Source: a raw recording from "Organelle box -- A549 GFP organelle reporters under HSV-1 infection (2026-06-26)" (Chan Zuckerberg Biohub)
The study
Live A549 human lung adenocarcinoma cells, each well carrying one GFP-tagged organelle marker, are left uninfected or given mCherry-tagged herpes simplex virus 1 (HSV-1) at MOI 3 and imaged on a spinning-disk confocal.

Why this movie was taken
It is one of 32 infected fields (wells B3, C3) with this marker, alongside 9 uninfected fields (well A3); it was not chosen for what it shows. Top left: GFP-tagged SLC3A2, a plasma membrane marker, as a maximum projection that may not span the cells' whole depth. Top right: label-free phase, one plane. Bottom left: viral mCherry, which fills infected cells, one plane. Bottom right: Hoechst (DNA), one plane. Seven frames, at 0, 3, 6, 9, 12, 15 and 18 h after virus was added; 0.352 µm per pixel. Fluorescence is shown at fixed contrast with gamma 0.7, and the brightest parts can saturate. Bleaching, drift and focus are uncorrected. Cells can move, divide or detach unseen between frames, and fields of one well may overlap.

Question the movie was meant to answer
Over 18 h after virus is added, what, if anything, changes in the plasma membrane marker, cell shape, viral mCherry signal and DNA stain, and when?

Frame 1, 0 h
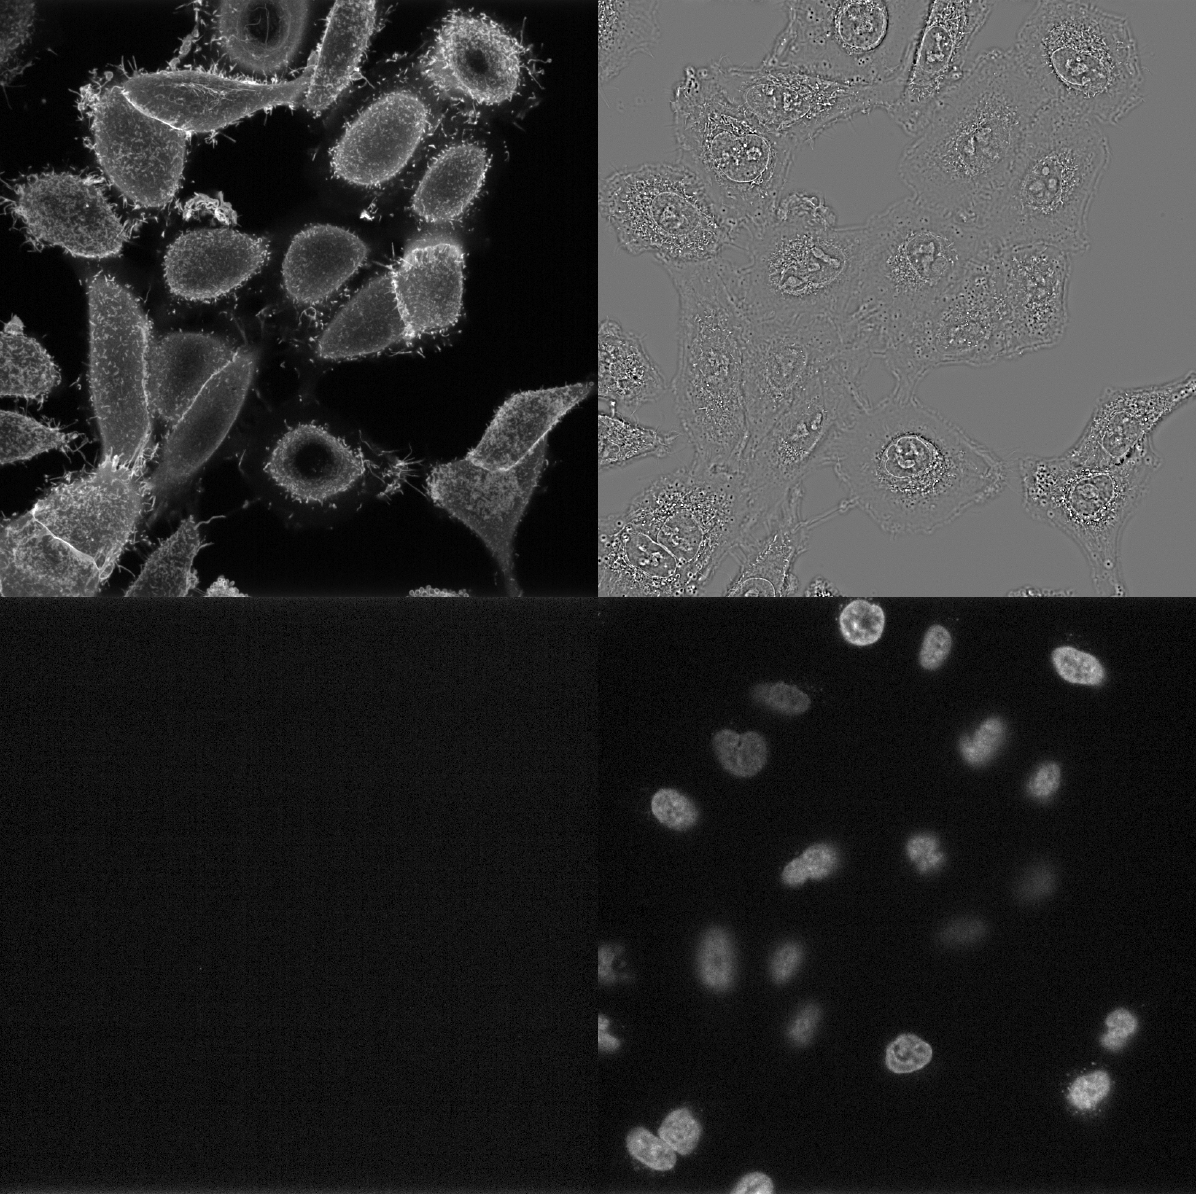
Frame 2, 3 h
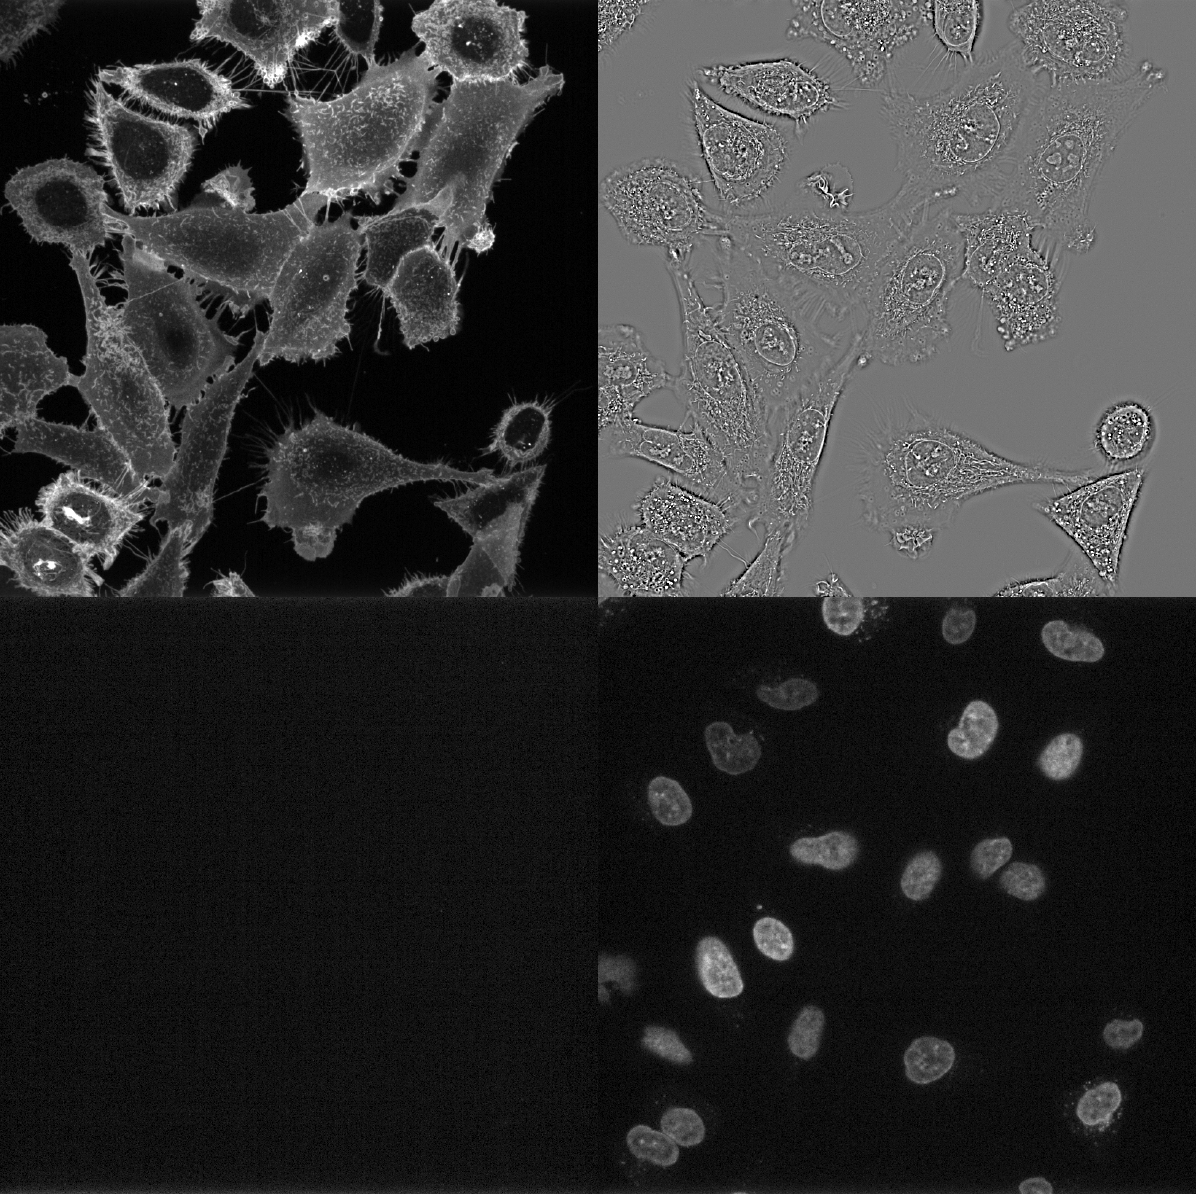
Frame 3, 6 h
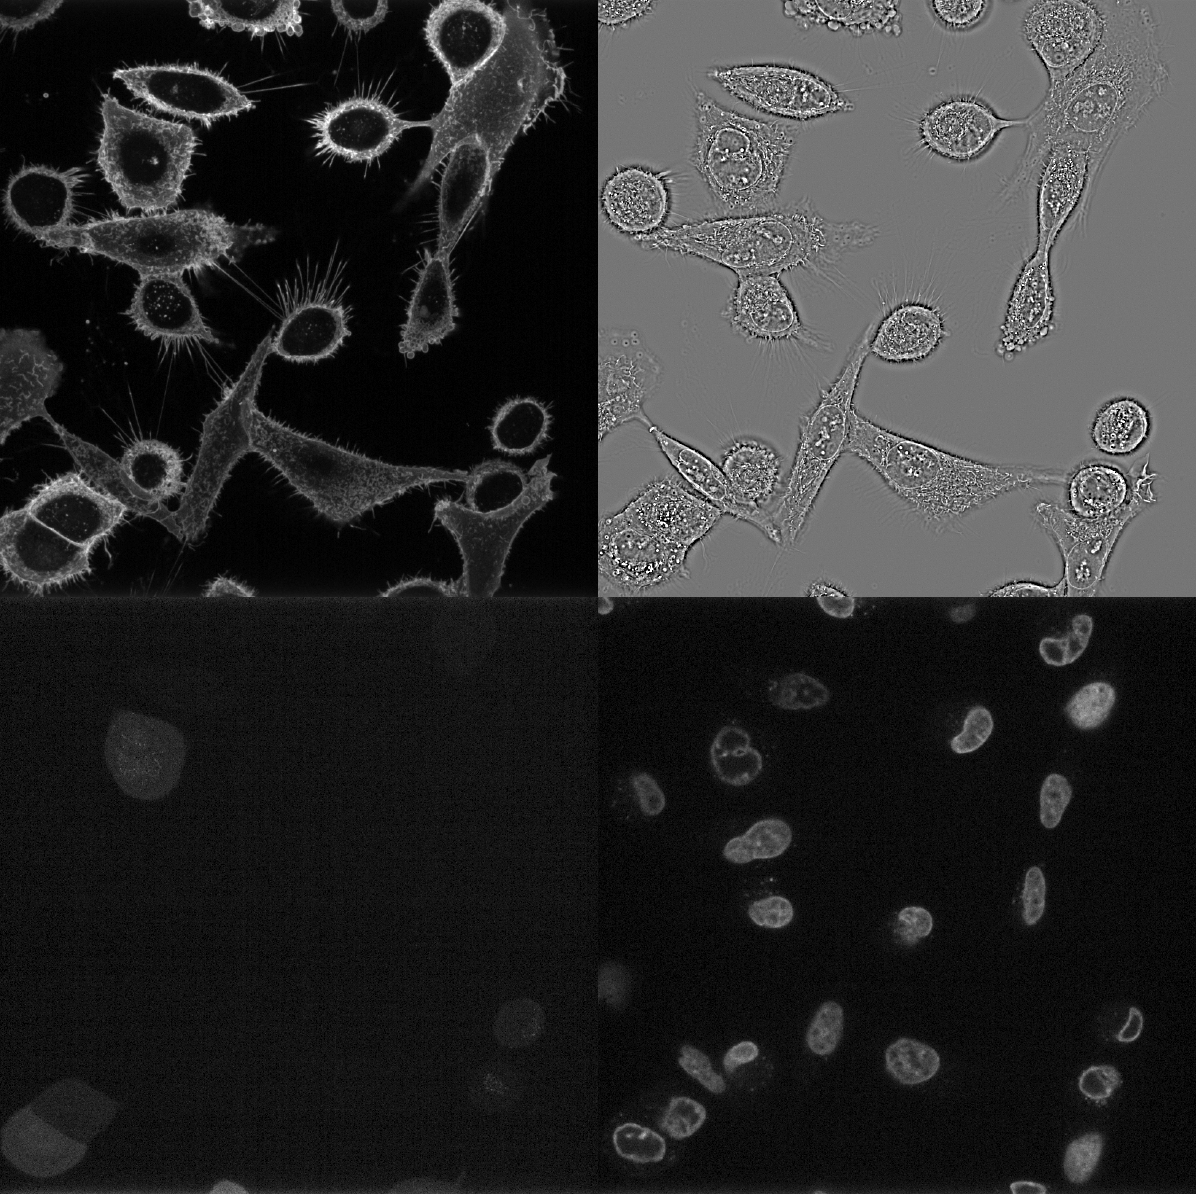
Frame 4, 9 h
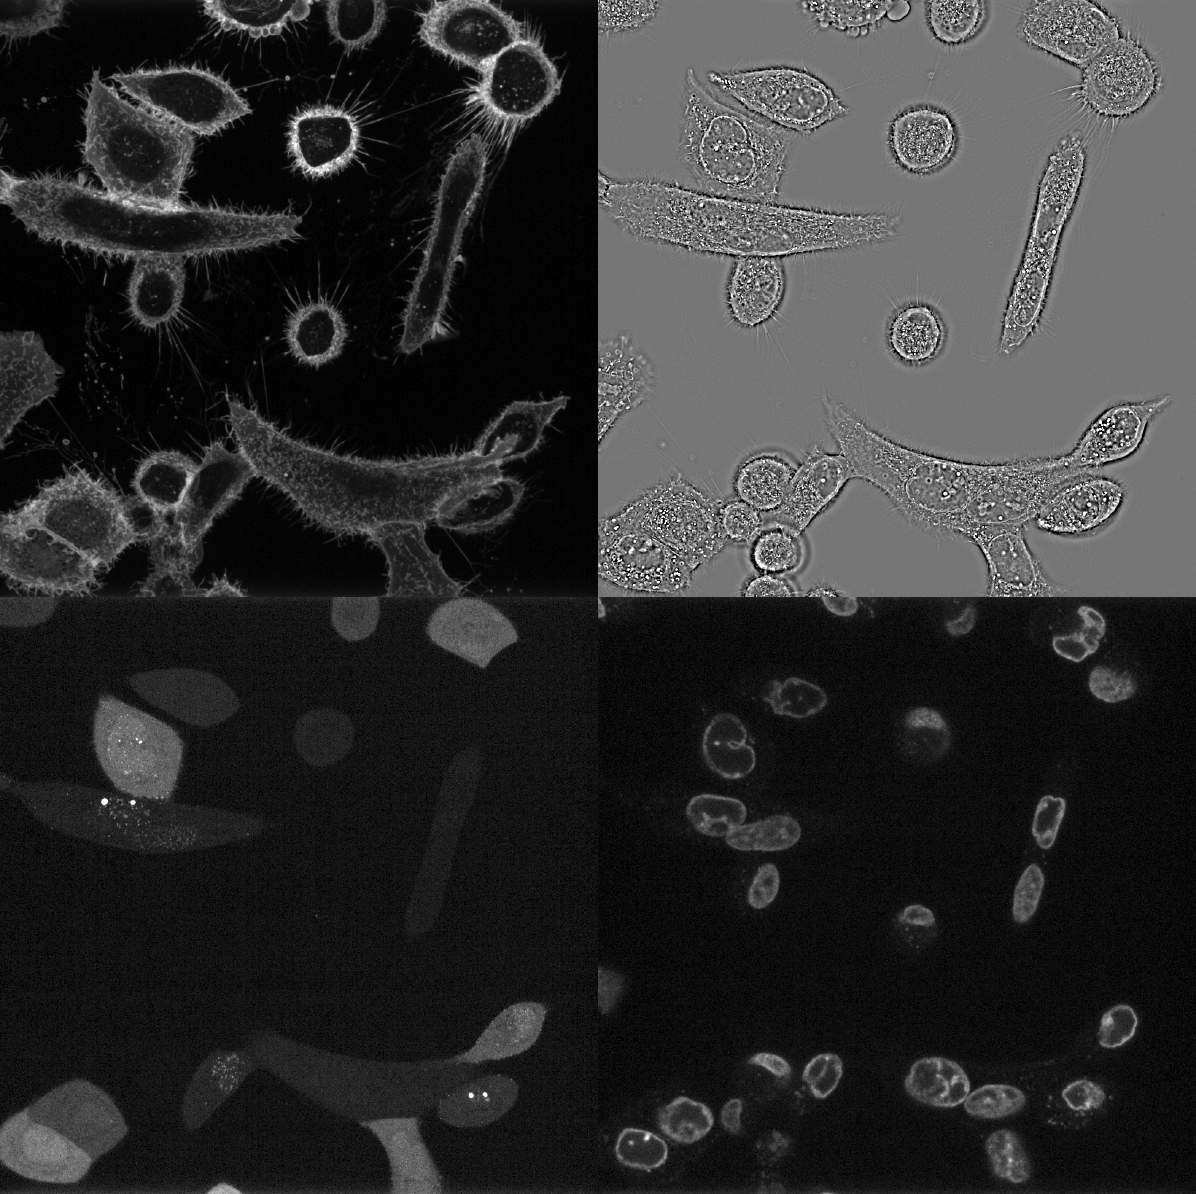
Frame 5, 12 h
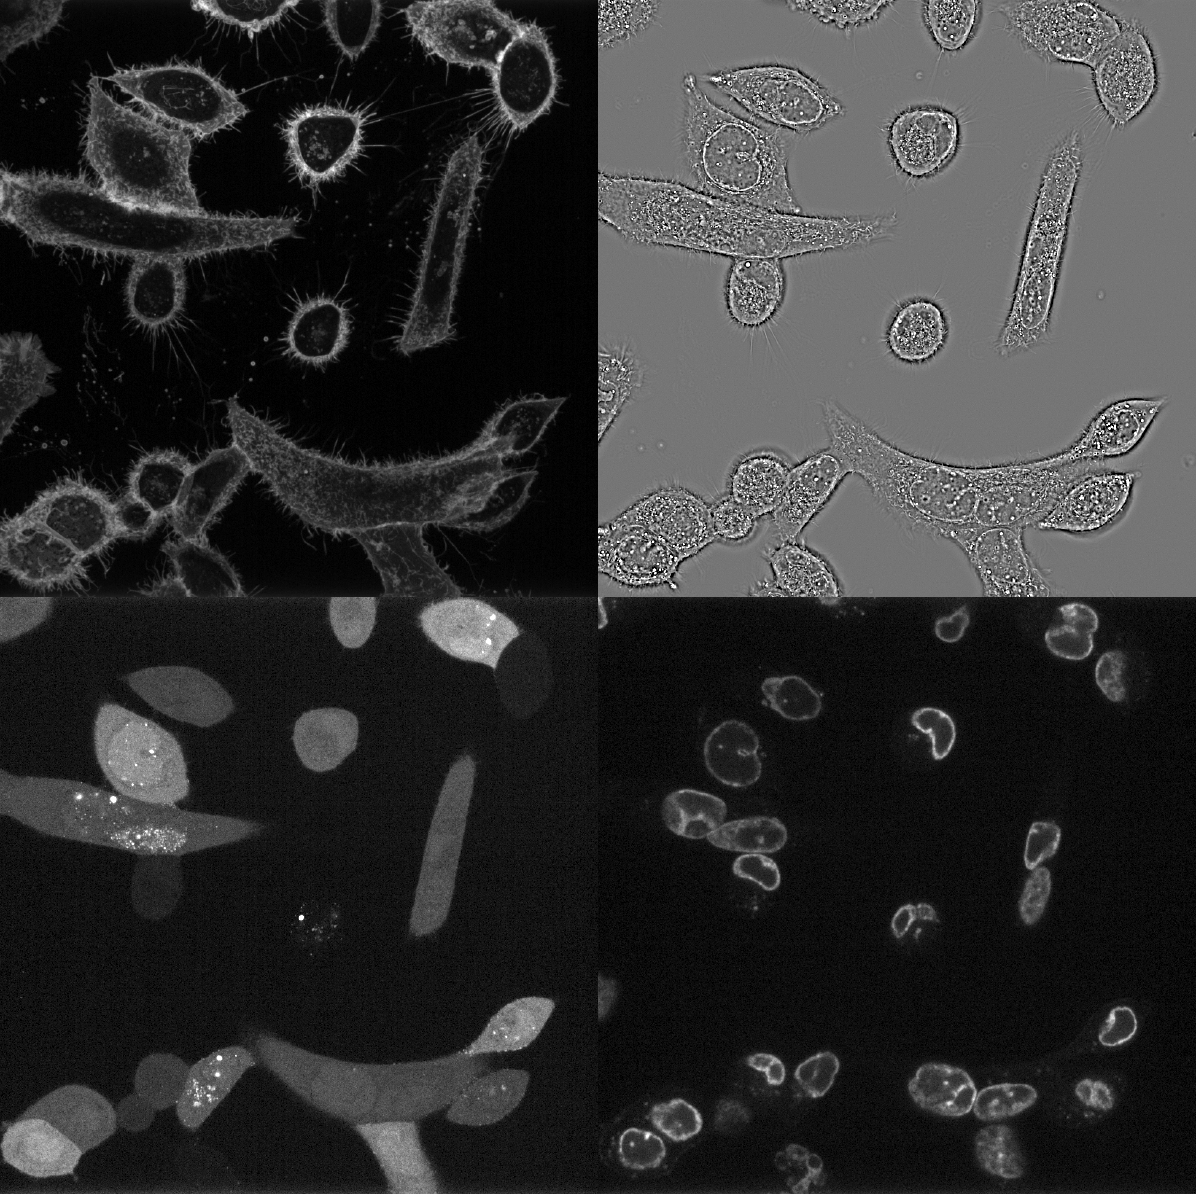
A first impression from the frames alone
Two infected cells probably fuse into one evenly filled binucleate rod within 3 h, while other touching pairs stay separate. Seen: two SLC3A2 outlines meeting at a narrow neck at 6 h become one outline with two nuclei, no internal seam and even mCherry, which then brightens uniformly through 15 h. Seen: the lower-left pair keeps its seam and unequal mCherry despite broad contact. Known: HSV-1 glycoproteins at the cell surface can drive fusion, although many strains form few syncytia. Inference: fusion is selective, so contact area and reporter level alone do not predict it. Re-merging of sister cells after incomplete cytokinesis is the main rival.

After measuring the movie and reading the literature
Herpes-infected cells fuse; nuclei can change hours apart
Between 6 and 9 hours after herpesvirus was added, two neighbouring lung cancer cells became one cell with two nuclei and evenly shared contents, yet only one nucleus showed the DNA rearrangement typical of infection over the next frames, up to 15 hours.

First, what is not tested: that virus causes the fusion. There is no glycoprotein block or fusion-defective virus, the strain is unnamed, and only 2 of 9 uninfected fields were opened. One of those gained a binucleate cell. All 6 probable fusions lie in well B3; 2 fields of well C3 gave none by eye.

What is seen is firm for the rod. At 3 h its two cells have separate outlines; at 6 h they meet at a bright SLC3A2 seam; at 9 h there is one outline, no seam in GFP or phase, and two nuclei. Viral mCherry, undetectable in both at 6 h, is even along the rod to about 10% from 9 to 15 h. The lower-left pair keeps its seam and a twofold or greater mCherry difference in the same images, so a seam would have been visible. GFP is a projection, which could hide a slanted membrane but would not level mCherry, which is one plane. The clearest mixing is in B_3_13: 0.113 against 0.011 across a seam at 9 h becomes 0.197 against 0.211 in one cell at 12 h. Fusion is the best reading, and virus the likely cause. The claim that fusion is selective is description only.

HSV-1 fusion is known, though called rare without syncytial mutation or drug. What remains new is inside the fused cells. In 4 of 6 at 9 h one nucleus is hollow, with DNA at its rim, and the partner filled; 3 of 6 still differ at 12 h and 2 of 6 robustly at 15 h. In the rod both were filled at 6 h. The measure finds no hollow nuclei in the two uninfected fields.

This should be read narrowly. Random pairs of nuclei in infected fields are discordant in 26-42% at 9 h, so fused nuclei look merely unsynchronised, as expected if each kept its own infection clock. Onset is known to vary by hours between cells, largely from events in the nucleus. One spindle equalised by 12 h, two fused cells were not scored as unequal, and hand-placed probes gave some stray values. Two cells already multinucleate at 3 h were in step at several frames, a suggestive contrast with small numbers. The Hoechst is one plane, and hollowing is only a proxy for viral replication. I found no report of this within fused cells. Z-stacks, two-colour cells and a replication-compartment marker would decide it.

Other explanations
1. Sisters re-merging after incomplete cytokinesis, about 8% for the rod. Against: two interphase nuclei with separate outlines at 3 h and no mitosis in the pair at any frame; the left pair's nuclei are about 155 px (55 µm) apart at 3 h. Division before 0 h is not excluded.
2. Stacked or pressed cells with an unseen seam, about 5%. Against: seams show in other pairs in the same projection, no boundary in phase, equal mCherry.
3. Fusion or binucleation unrelated to virus, about 15%. For: 1 gain in 2 uninfected fields and 0 events in 2 C3 infected fields. Against: the control nuclei are alike and no mixing can be measured there.
4. Misidentification across 3 h: low for the rod, moderate for the lower-right cell and the B_3_13 partners.
For unequal nuclei: (a) one Hoechst plane cuts nuclei at different heights; this would not explain 0% hollow nuclei in controls, but can distort single frames; (b) the cells were infected at different times and simply kept their own timing, which is the plainest account; (c) one partner nucleus never received virus.

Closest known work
Nearest opened: PMC5962101 (passages), HSV-1 fusion and PTP1B in Vero cells. Same: HSV-1 cell-cell fusion; it says fusion rarely occurs in HSV-1 infections, and that wild-type virus forms syncytia with salubrinal. Differs: fixed cells scored at 3 or more nuclei, no per-nucleus timing. Left as new: live two- and three-cell mergers in A549, and unequal nuclei inside them.
PMC5671993 (opened, passages): onset of HSV-1 mCherry differs by more than 3 h between cells, main variation attributed to events in the nucleus. Same idea; separate cells only.
PMC6832731 (opened, passages): chromatin margination accompanies replication-compartment growth; no fused cells in the passages read.
PMC13556964 (opened, passages): review; clinical isolates rarely syncytial.
PMC7948757 (opened, keyword passages): live reporter stages; nothing on fused cells in the passage returned.
PMC10892784 (not opened): hyperfusogenic gB of strain ANG.

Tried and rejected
Division within the movie. A check nuclear segmentation merged touching nuclei at 12-18 h and was dropped. Watershed agrees for the rod at 9-15 h but is unreliable for the left, lower-right and 18 h nuclei: it gave 0.84/0.84 for the lower right at 12 h where the ray measure gave 0.40/1.04, so that cell is not counted. Ray values depend on hand-placed points: in already-multinucleate cells they gave 0.53/0.88, 0.59/0.94 and 0.46/1.04 at single frames where the nuclei look alike. Hollowing also differs in the unfused lower-left pair (9 h 0.26/0.47). A late fusion of the rod with the cell above was considered: mCherry converges (15 h 0.18-0.25 vs about 0.30; 18 h 0.33 vs 0.40) but a GFP seam remains at 18 h, so it is not counted. Fusion rate across all 32 infected and 9 uninfected fields was not run (5-movie limit). Searches 27, 32, 33 and 37 on nuclei in syncytia found no match.

